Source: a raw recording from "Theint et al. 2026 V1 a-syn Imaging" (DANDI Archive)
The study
Thy1-jRGECO1a mice were injected in primary visual cortex (V1) with alpha-synuclein pre-formed fibrils, which seed aggregates, or a control solution, then imaged awake through a cranial window over the following months. The authors ask how cortical alpha-synuclein pathology affects spontaneous and visually evoked neuronal activity.

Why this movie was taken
It is one of many recordings made to compare activity between groups and over time; it was not chosen for its content. Awake, head-fixed, 1 month after injection; fibril or control is not stated. Two-photon imaging of upper-layer V1, 200 µm deep. jRGECO1a brightens when neurons and their processes fire; it does not report aggregates. Left: fluorescence, fixed contrast. Right: dF/F against each pixel's 30th percentile in this clip, 0% black to +62% white; faint flickering grain is photon noise. By protocol, gratings in one of 8 directions were shown to the opposite eye for 1 s, with 3 s gray between; onsets and directions are not in the file. Excerpt (raw frames 366-965 of 1500, 10 Hz), 4 averaged per frame: 150 frames, 0.4 s apart, 0-59.6 s. Pixels 1.1 µm. Rigidly aligned; depth motion remains; no bleaching correction. The picture may be rotated or mirrored.

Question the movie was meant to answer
Which neurons or processes in this V1 field change in fluorescence during grating presentation, when, and by how much?

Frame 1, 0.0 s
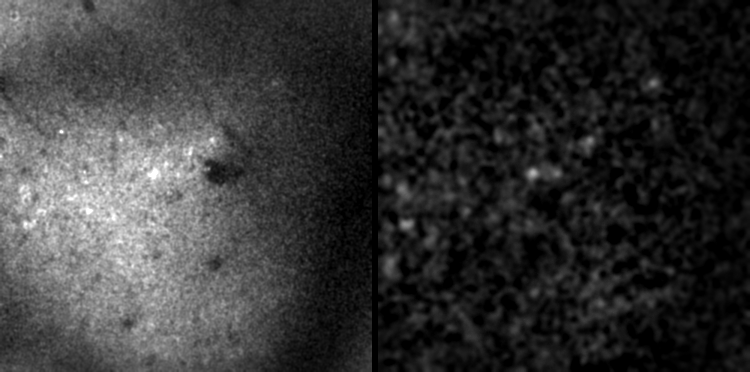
The system is the upper-layer circuit of primary visual cortex in an awake mouse, probably layer 2/3 at this depth. Excitatory pyramidal neurons carry jRGECO1a here, within a felt of dendrites and axons, some of it probably apical dendrite from deeper cells. When a neuron spikes, voltage-gated channels admit calcium, the sensor binds it and brightens, then dims as calcium is cleared; in V1 of Thy1-jRGECO1a mice the signal halves in only about 110-180 ms (PMC6181368). In mouse V1 many of these cells prefer certain grating directions, so each 1 s stimulus should recruit a sparse and changing subset. The study asks whether seeded alpha-synuclein alters that recruitment or spontaneous firing, but this animal's group is not stated.

At this moment the network is mostly quiet. Diffuse neuropil fluorescence dominates, and few cell bodies stand out. Sharp dark gaps, including one near the centre of the field, are probably blood vessels, which hold no sensor; the broad dim side probably reflects poorer light delivery or collection, so activity there would be harder to detect. Above the photon noise, only a few small sites are elevated: a close pair beside the central dark gap, and fainter ones elsewhere. They could be small somata or dendrites with residual or ongoing calcium. A single frame cannot tie them to a grating.

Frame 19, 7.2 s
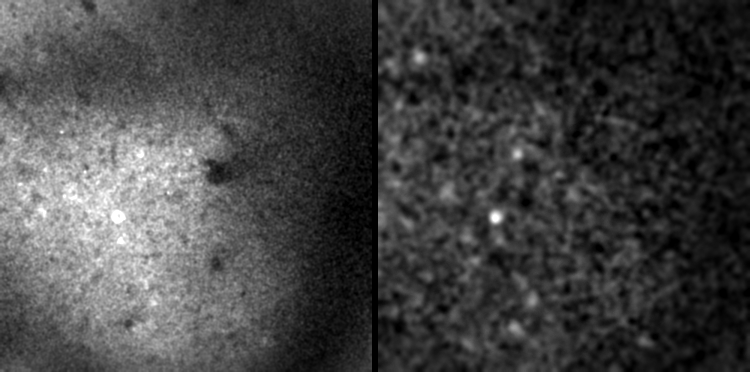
The network fires in brief, sparse bouts, with different neurons active from one to the next. Signal dips across the field at 0.8 s and returns by 1.2 s, when one cell near the edge of the better-lit side flares. At 1.6 s two other neurons, one close to the central vessel and one deep in the bright region, brighten strongly and stay bright to 2.4 s, when roughly ten compact sites are elevated together. All are near baseline by 3.2 s. With so fast a sensor, staying bright for about a second means that these two cells kept firing.

Shared grating drive could produce the synchrony, but so could a spontaneous population event; without onset times this bout alone cannot separate them. At 6.8 s another pair flares. By 7.2 s one of them, with a rounded outline that fits a cell body, still dominates, while the other has fallen by half. The site that was active at 0.0 s near the field's edge brightens again at 4.4-5.2 s, so some cells are recruited repeatedly.

From 3.6 s the neuropil is also raised on the brighter side, and it reaches about 14% above baseline at 7.2 s, perhaps from distributed dendritic and axonal activity, though depth motion could do the same.

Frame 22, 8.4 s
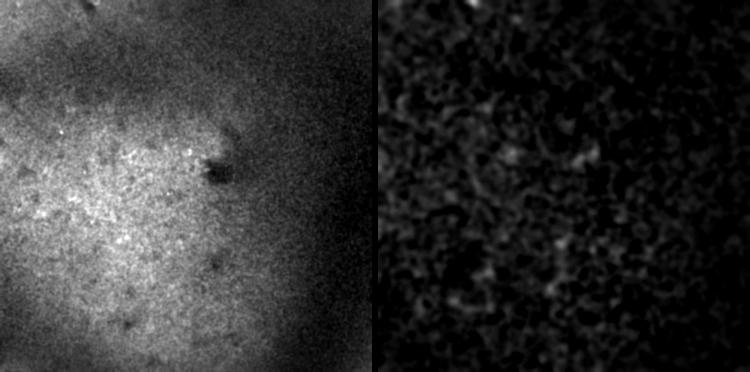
Activity passes between small, separate groups of neurons, and each bout is over within a frame or two. The rounded cell that dominated at 7.2 s has no trace at 7.6 s. A different compact cell, with several weaker ones toward the nearer field edge, is bright only at 8.0 s and leaves a faint trace by 8.4 s.

Such rapid losses fit cells that stop spiking: with the signal halving in 110-180 ms in Thy1-jRGECO1a cortex (PMC6181368), a transient should shrink to a trace within one 0.4 s frame or two. Movement in depth could still sharpen the changes, because neuropil stays 11-14% above baseline until 8.0 s and then drops to about 5% across the field, faster than its earlier climb. Reduced distributed activity would look much the same.

At 8.4 s only faint sites remain, including one or two beside the central vessel, near the pair seen at 0.0 s. No grating response can be assigned.

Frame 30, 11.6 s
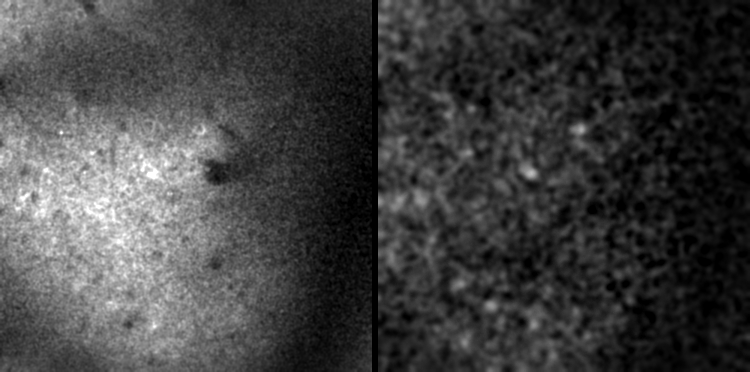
Single neurons and the neuropil around them now follow separate courses. At 8.8 s the cell that was weakly active at 0.0 s and 4.4-5.2 s, at the lit edge of the field, gives one of the strongest transients so far, as does a second site in a far corner, while the surrounding neuropil stays low and dips below baseline at 9.2 s. The first cell is fading by then and no longer evident at 9.6 s, when two other cells nearby are active, and by 10.0-10.4 s the field is nearly silent.

By 11.2 s the pattern reverses: neuropil rises across the better-lit side and reaches about 13% at 11.6 s, though individual cells are only modestly active. One cell between the central vessel and the bright region, at the site of the brighter member of the 0.0 s pair, stays elevated in both frames, as expected for a neuron that keeps spiking. At 11.6 s a ring-shaped soma beside the vessel joins it, the ring fitting cytoplasmic sensor around an unlabelled nucleus.

The neuropil rise could be distributed axonal and dendritic activity, perhaps grating-driven, but more somatic outlines emerge at 11.6 s, so a depth shift may contribute.

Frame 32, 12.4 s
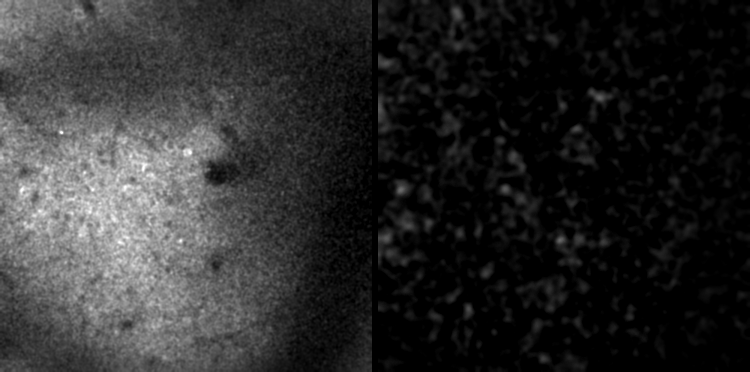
Two neurons peak together at 12.0 s, then the signal across the field collapses. The ring-shaped soma near the central vessel, modest at 11.6 s, becomes strongly elevated, as does a second cell on the far side of the bright region. Meanwhile the other prominent cell of 11.6 s has already faded, so these neurons do not simply rise and fall as one.

By 12.4 s only faint traces remain at the two peak sites, which is what brief firing followed by fast calcium clearance would leave. Neuropil falls at the same time from about 10% to baseline, on the dim side as well. The ring is no longer visible, while another small soma stands out near the vessel with little dF/F, which suggests that it is bright at rest and perhaps now better in focus. A change of imaging depth would explain that swap and part of the neuropil drop, but the end of distributed activity would also lower the neuropil, and real spiking, with or without a grating, probably produced the two somatic peaks.

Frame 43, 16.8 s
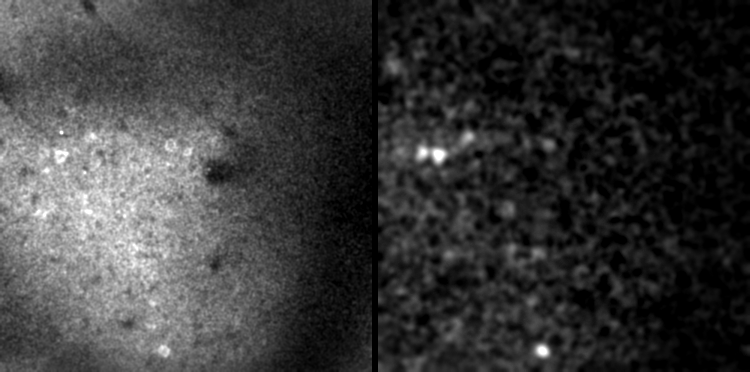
The circuit goes through a dip in which only isolated cells are active and then enters another sparse bout. At 12.8 s one soma between the central vessel and the bright region flares while the surrounding signal is at or below baseline, so it probably fires. By 13.2 s it is gone and signal is below baseline almost everywhere. So broad a drop is more likely a depth shift than neurons falling silent together.

By 14.0 s the neuropil has recovered, and one ring-shaped soma at the field's edge, beside a vessel, flares and is weaker by 14.4 s. Neuropil stays mildly raised through 15.2 s with hardly any strong somata, so diffuse signal again does not track cell-body firing.

At 16.0 s several scattered cells brighten weakly. One, at the opposite edge, is lost at 16.4 s and then strong at 16.8 s, which suggests a separate second burst or a brief loss of focus. Two adjacent somata, with a weaker third nearby, are bright at 16.8 s while the surrounding neuropil rises only a little, favouring real transients over a focus shift. Shared grating preference could link these cells, as could spontaneous co-activity.

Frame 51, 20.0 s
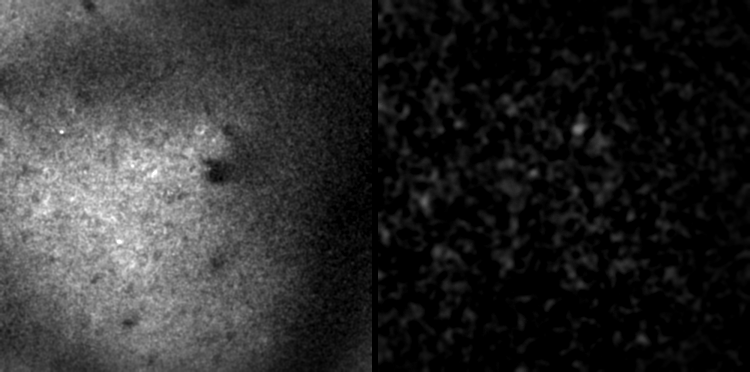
Two sets of neurons become active in quick succession, partly overlapping, and then the field falls back. At 17.2 s the adjacent pair and the edge cell from 16.8 s stay bright, the pair's weaker neighbour strengthens, and another soma appears near that edge. Holding for two or three frames needs continued spiking, and by 18.0 s the pair has dimmed stepwise to a trace, as fast calcium clearance would produce.

A soma near the central vessel is already strong at 17.6 s, weakens at 18.0 s and flares again at 18.4-18.8 s, the second time with two cells on the dimmer side. At 18.8 s another soma strengthens beside the vessel. A faint beaded line at 18.4 s could be a dendrite. By 19.6 s a different cell leads, at the site that was active at 0.0 and 11.2-11.6 s.

Gratings begin 4 s apart, so the peaks at 17.2 and 18.4 s, about 1.2 s apart, cannot both be onset responses to successive stimuli; one could be an offset response, spontaneous, or cells moving into focus. At 20.0 s the whole field sinks to about its baseline, so quieter neuropil and movement are both possible.

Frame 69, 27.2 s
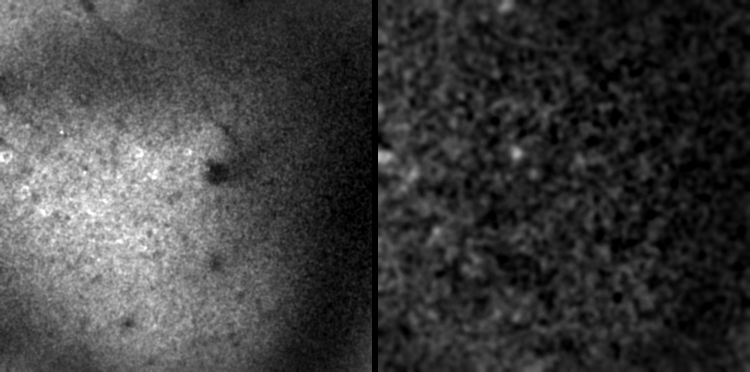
The circuit passes through a low period, one neuron then fires for about a second, and a scattered bout and a sharp field-wide dip follow. From 20.4 to 22.0 s signal is mostly below baseline, with a single rise at 21.2 s that brings only weak somatic sites. At 23.2 s one compact soma between the central vessel and the bright region brightens to over 50% and holds there until 24.0 s. Its site is the one that led at 19.6 s, and neuropil barely changes meanwhile, so sustained spiking explains it better than a focus shift does. Its active periods so far, from 11.2, 19.6 and 23.2 s, lie near multiples of the 4 s grating cycle, a hint that it follows the stimulus.

At 24.4 s that cell has faded and about six other scattered somata are bright, which favours recruitment of a different group; two or three remain at 24.8 s.

At 26.0 s signal falls below baseline almost everywhere, most likely because the brain moved in depth; a brief blood-volume increase absorbing light is less likely. By 27.2 s neuropil has rebounded even on the dim side and several ring-shaped somata appear. That rebound probably mixes refocusing with firing.

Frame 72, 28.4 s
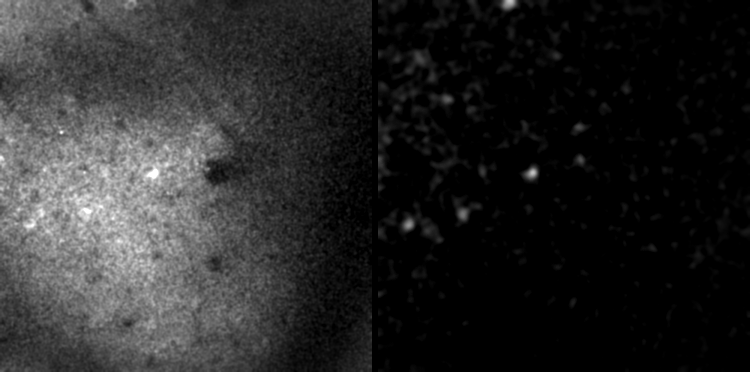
Individual neurons now stand out against a silenced background, as the diffuse signal fades from 27.2 to 28.0 s and then drops below baseline across most of the field at 28.4 s. The soma that led at 27.2 s has nearly faded by 27.6 s, while a cell beside the central vessel rises and peaks at 28.0 s, leaving only a faint trace.

At 28.4 s three other somata on the better-lit side brighten together in both raw fluorescence and dF/F. The strongest lies where a faintly elevated soma was visible at 27.2 s, probably the cell that flared at 23.6 s, so renewed spiking is plausible. A neuron at the field's edge, weakly elevated at 27.2 and 28.0 s, also strengthens.

The abrupt neuropil drop again suggests a depth shift, which could have brought some of these somata into focus. Because they oppose the falling background, firing probably contributes, but neither a grating response nor shared tuning can be established.

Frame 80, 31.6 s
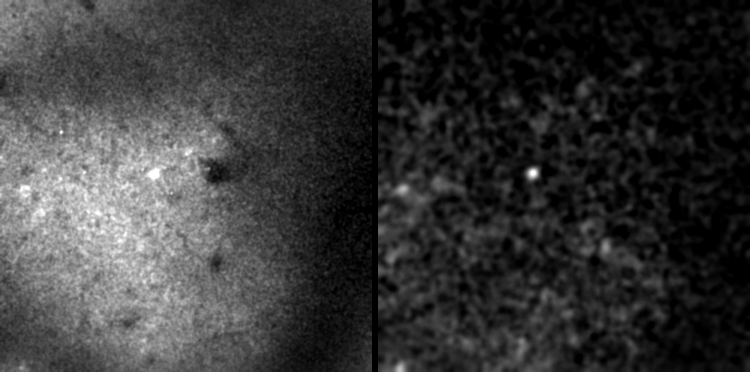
One neuron is repeatedly active across this interval, while others near it join only briefly. The soma that led at 28.4 s, between the central vessel and the bright region, fades at 28.8 s, just as a ring-shaped soma beside the vessel flares and a weaker cell farther into the bright region appears. Neuropil rises briefly at 29.2 s, but by 29.6-30.0 s nearly the whole field is about 6-12% below baseline, again more likely a depth shift than shared silencing, so these cells' true off-times are hidden.

The recurring soma shows weakly at 30.4 s, is lost at 30.8 s, and is strong at 31.2 and 31.6 s. A second site near the field's edge builds from 30.8 s to a strong peak at 31.2 s, when the weaker cell of 28.8 s also reappears. At 31.6 s the recurring cell stays bright, so it probably keeps spiking, while the others have faded, as their calcium would within one frame once firing stopped.

The recurring cell's strongest periods so far began at 11.2, 19.6, 23.2 and 31.2 s, all near the same point of a 4 s cycle. That matches the grating protocol better than random timing would, although its flare at 28.4 s lies off this beat and no stimulus times confirm the link.

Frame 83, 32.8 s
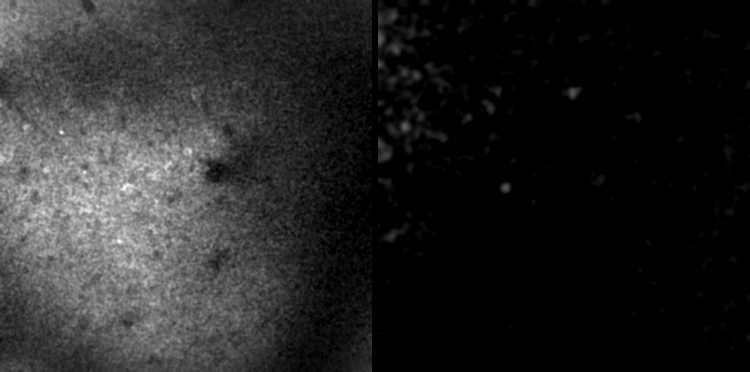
The recurring neuron finally dims, and a small group of neighbours deeper in the bright region takes over before the field signal collapses. The recurring soma stays visible but about half as bright at 32.0 s and is nearly gone by 32.4 s. This graded fall fits spiking that ends and calcium that is then cleared quickly, about a second after the cell lit up, which is close to the length of one grating.

At 32.4 s about three adjacent somata are elevated while neuropil is no higher than before, so local firing is plausible. However, their rings emerge just as the two ring-shaped cells nearer the field's edge vanish and another appears at the edge itself, suggesting that a different plane may also be entering focus.

By 32.8 s most of the field is 8-10% below baseline, yet one corner stays at baseline. So uneven a change favours brain movement, perhaps with tilt, over shared silencing. The strongest of the three somata persists faintly, consistent with remaining calcium. The three could share a grating response, but a single bout cannot show it.

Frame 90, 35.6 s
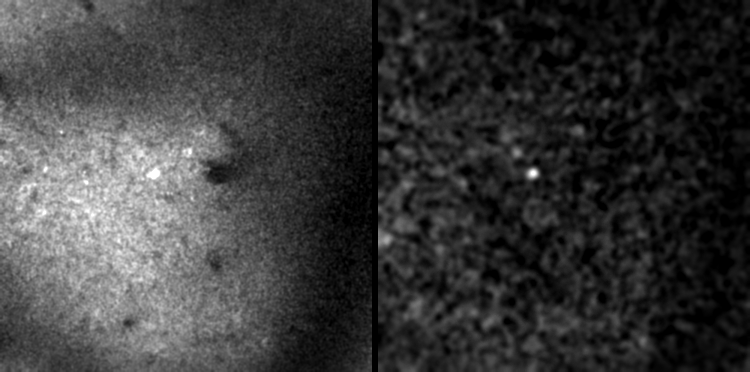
The network recovers from the dip and enters another sparse bout, passing from one neuron to the next. Neuropil returns by 33.6 s with several weak, scattered somata. As so many return together, refocusing probably contributes.

At 34.4 s a soma near the field's edge flares strongly, as does a cell between the central vessel and the bright region. The edge cell then dims stepwise to a trace by 35.2 s, continuing even as neuropil dips and rebounds, so its firing probably slowed and stopped. Another soma deeper in the bright region is strong only at 34.8 s and gone one frame later, as a short burst would look with this fast sensor.

By 35.2 s a cell about one soma-width from the fading vessel-side cell brightens, and it strengthens at 35.6 s while neuropil rises only slightly, so continued spiking is likely. It lies exactly at the recurring neuron's site and lights up 4.0 s after its last strong onset at 31.2 s. That interval equals the grating cycle, so a stimulus-linked response is now more likely than spontaneous firing for this cell; the others show no such repeat.

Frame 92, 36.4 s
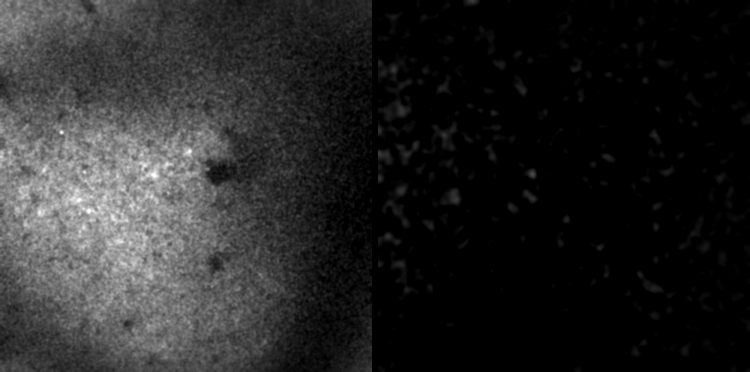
The recurring neuron completes about a second of firing and then goes dark. At 36.0 s its soma is at least as bright as at 35.6 s, although the surrounding neuropil has fallen, so spiking explains its signal better than refocusing. Its bright period, 35.2 to 36.0 s, is about the length of one grating. A ring-shaped soma beside the central vessel also strengthens, as does a cell at the field's edge that was weakly elevated at 35.6 s. These three oppose the falling background, which favours genuine, overlapping activity in separate neurons.

By 36.4 s signal is about 5% below baseline almost everywhere, and the brightest soma has shrunk to a faint trace in one frame. Calcium clearance in this transgenic line is fast enough for that if the cell stopped spiking, while the drop in the whole field, including the dim side, points to a depth shift as well. The ring beside the vessel vanishes with it. Both causes may act together, so the exact moment when these neurons stopped is uncertain.

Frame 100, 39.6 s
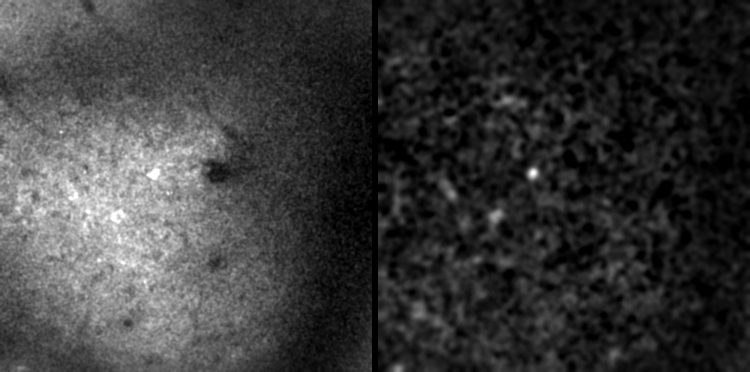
The circuit recovers from the dip and passes activity between spatially separate groups of neurons. At 36.8 s neuropil partly returns with one compact soma deep in the bright region, before a second dip at 37.2 s. By 37.6 s a different cell, toward the far edge, flares strongly. It leaves only a trace at 38.0 s, when a soma about 20 µm away brightens and stays elevated at 38.4 s, so these are probably nearby neurons firing in turn. A cell at the field's edge builds from 38.0 s to the strongest signal at 38.4 s and is still elevated at 38.8 s without a comparable neuropil rise, which favours spiking over refocusing.

By 39.2 s that group has gone, and the recurring soma between the central vessel and the bright region is elevated despite low surrounding neuropil. It strengthens at 39.6 s, joined by a weaker soma, as neuropil rises broadly. Its onset comes 4.0 s after that at 35.2 s and 8.0 s after that at 31.2 s. Three successive steps on the grating cycle support a stimulus-linked response, whereas the 37.6-38.4 s cells fire at another phase and could reflect offset or spontaneous firing.

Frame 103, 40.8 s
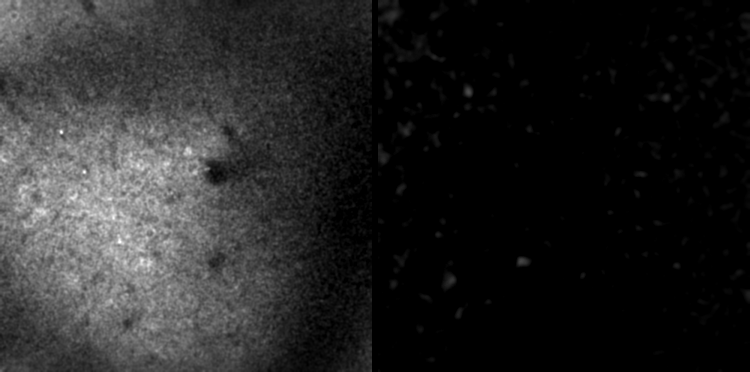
Activity passes to a different neuron, and then the signal fades over about a second. The recurring soma that led at 39.6 s is lost by 40.0 s, a shorter active period than its previous one, just as a cell deeper in the bright region flares to one of the strongest signals so far. A faint elongated elevation already marked that cell's site at 39.6 s, and the surrounding neuropil is falling, so a burst of spikes is likely, although refocusing could exaggerate both changes.

The ring-shaped soma between them holds through 40.0 s, leaving faint remains at 40.4 s. The flaring cell also drops to a trace in one frame. Both courses fit spiking that ends while calcium is cleared within a few hundred milliseconds.

By 40.8 s nearly the whole field is about 5-9% below baseline, least so in the far corners. This again favours a depth shift over shared silencing, so later firing is hidden. The flaring cell fires just after the recurring one and could belong to the same grating response, but it has not yet repeated on the 4 s cycle.

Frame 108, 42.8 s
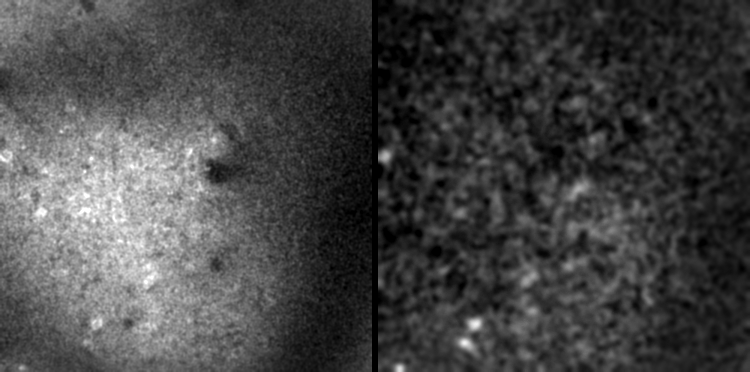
The circuit recovers from the dip and recruits a small cluster of neurons, this time with a gradual rise. At 41.2 s one soma deep in the bright region flares almost alone. It vanishes by 41.6 s as the field dips again, so a short burst, refocusing or both may shape its brief appearance. At 42.0 s a cell at the field's edge, the one that peaked at 38.4 s, is strong for a single frame.

Two adjacent somata near that edge behave differently: weak at 42.0 s, they strengthen to a peak at 42.8 s, as sustained spiking would produce. Beside the small site that kept a trace at 40.8 s, another soma brightens at 42.4 s and has partly faded by 42.8 s, while neuropil keeps rising, which favours its own calcium transient.

Neuropil climbs from below baseline at 41.6 s to about 12% at 42.8 s, and to about 20% on the dim side. Earlier rises peaked at 31.6, 35.6 and 39.6 s, so this one continues a roughly 4 s rhythm, as distributed grating-driven input would. More somatic rings emerge too, so a depth shift, perhaps itself timed to the stimulus, probably contributes.

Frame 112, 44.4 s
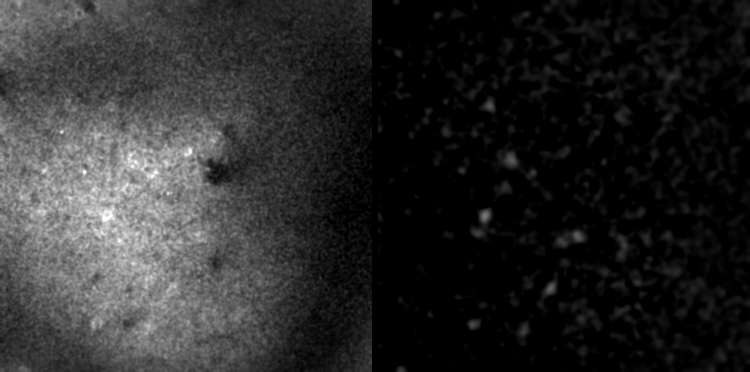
The recurring neuron between the central vessel and the bright region fires for about a second, while the cells active at 42.8 s drop out. Its soma flares at 43.2 s against falling neuropil, strengthens at 43.6 s and stays bright at 44.0 s. This sustained course fits repeated spiking better than refocusing does. It begins 4.0 s after the cell's last onset, the fourth in a row on the grating cycle (31.2, 35.2, 39.2, 43.2 s), and lasts about as long as one grating. A response to most of the directions shown would look like this, though a stimulus-timed movement or arousal signal could also pace it.

The adjacent pair near the edge has weakened by 43.2 s, as expected if firing stopped and calcium was cleared. Another soma, at the opposite edge, is strong only at 43.6 s, probably a brief burst.

At 44.4 s the better-lit side falls below baseline while the dim side dips less, and the leading soma shrinks to a faint trace. New somatic outlines favour a depth shift over shared silencing for the field-wide drop. The weak scattered sites that remain may be cells newly in focus or modestly active.

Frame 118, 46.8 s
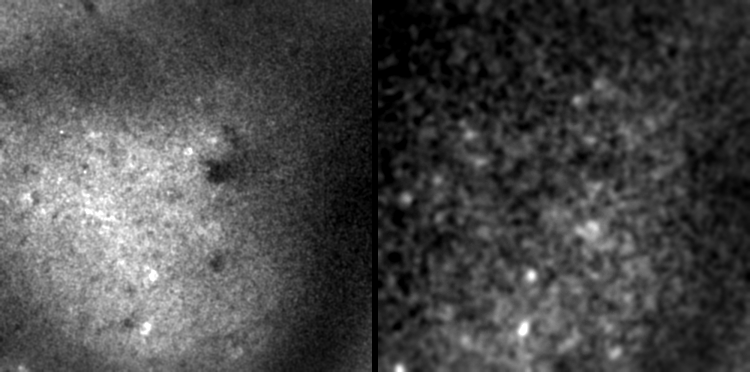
The network dips, partly recovers and dips again before activity spreads widely, and much of this cycle is probably movement in depth. Signal drops nearly everywhere at 44.8 s, returns at 45.2 s and drops again at 45.6 s. One edge soma, the cell that flared at 8.8 and 34.4 s, is faint at 44.8 s, becomes a bright ring at 45.6 s against the second dip, then disappears by 46.0 s. Firing may explain its rise, but its best visibility during a dip suggests focus too. A ring beside the central vessel appears at 45.2 s, is lost at 45.6-46.0 s and flares at the same site at 46.4 s; two bursts or two returns of its plane could do this.

At 46.8 s that neuron is gone, while another soma strengthens from 46.4 s and a second flares where a weak signal existed at 44.4 s; spiking probably contributes to both. Neuropil climbs from 46.0 s to the clip's highest level so far, about 14% on the better-lit side and 23% on the dim side. This peak comes 4.0 s after that at 42.8 s, as grating-driven input would, but one corner stays dark and a thin, dendrite-like streak appears, so tilt and refocusing remain mixed with it.

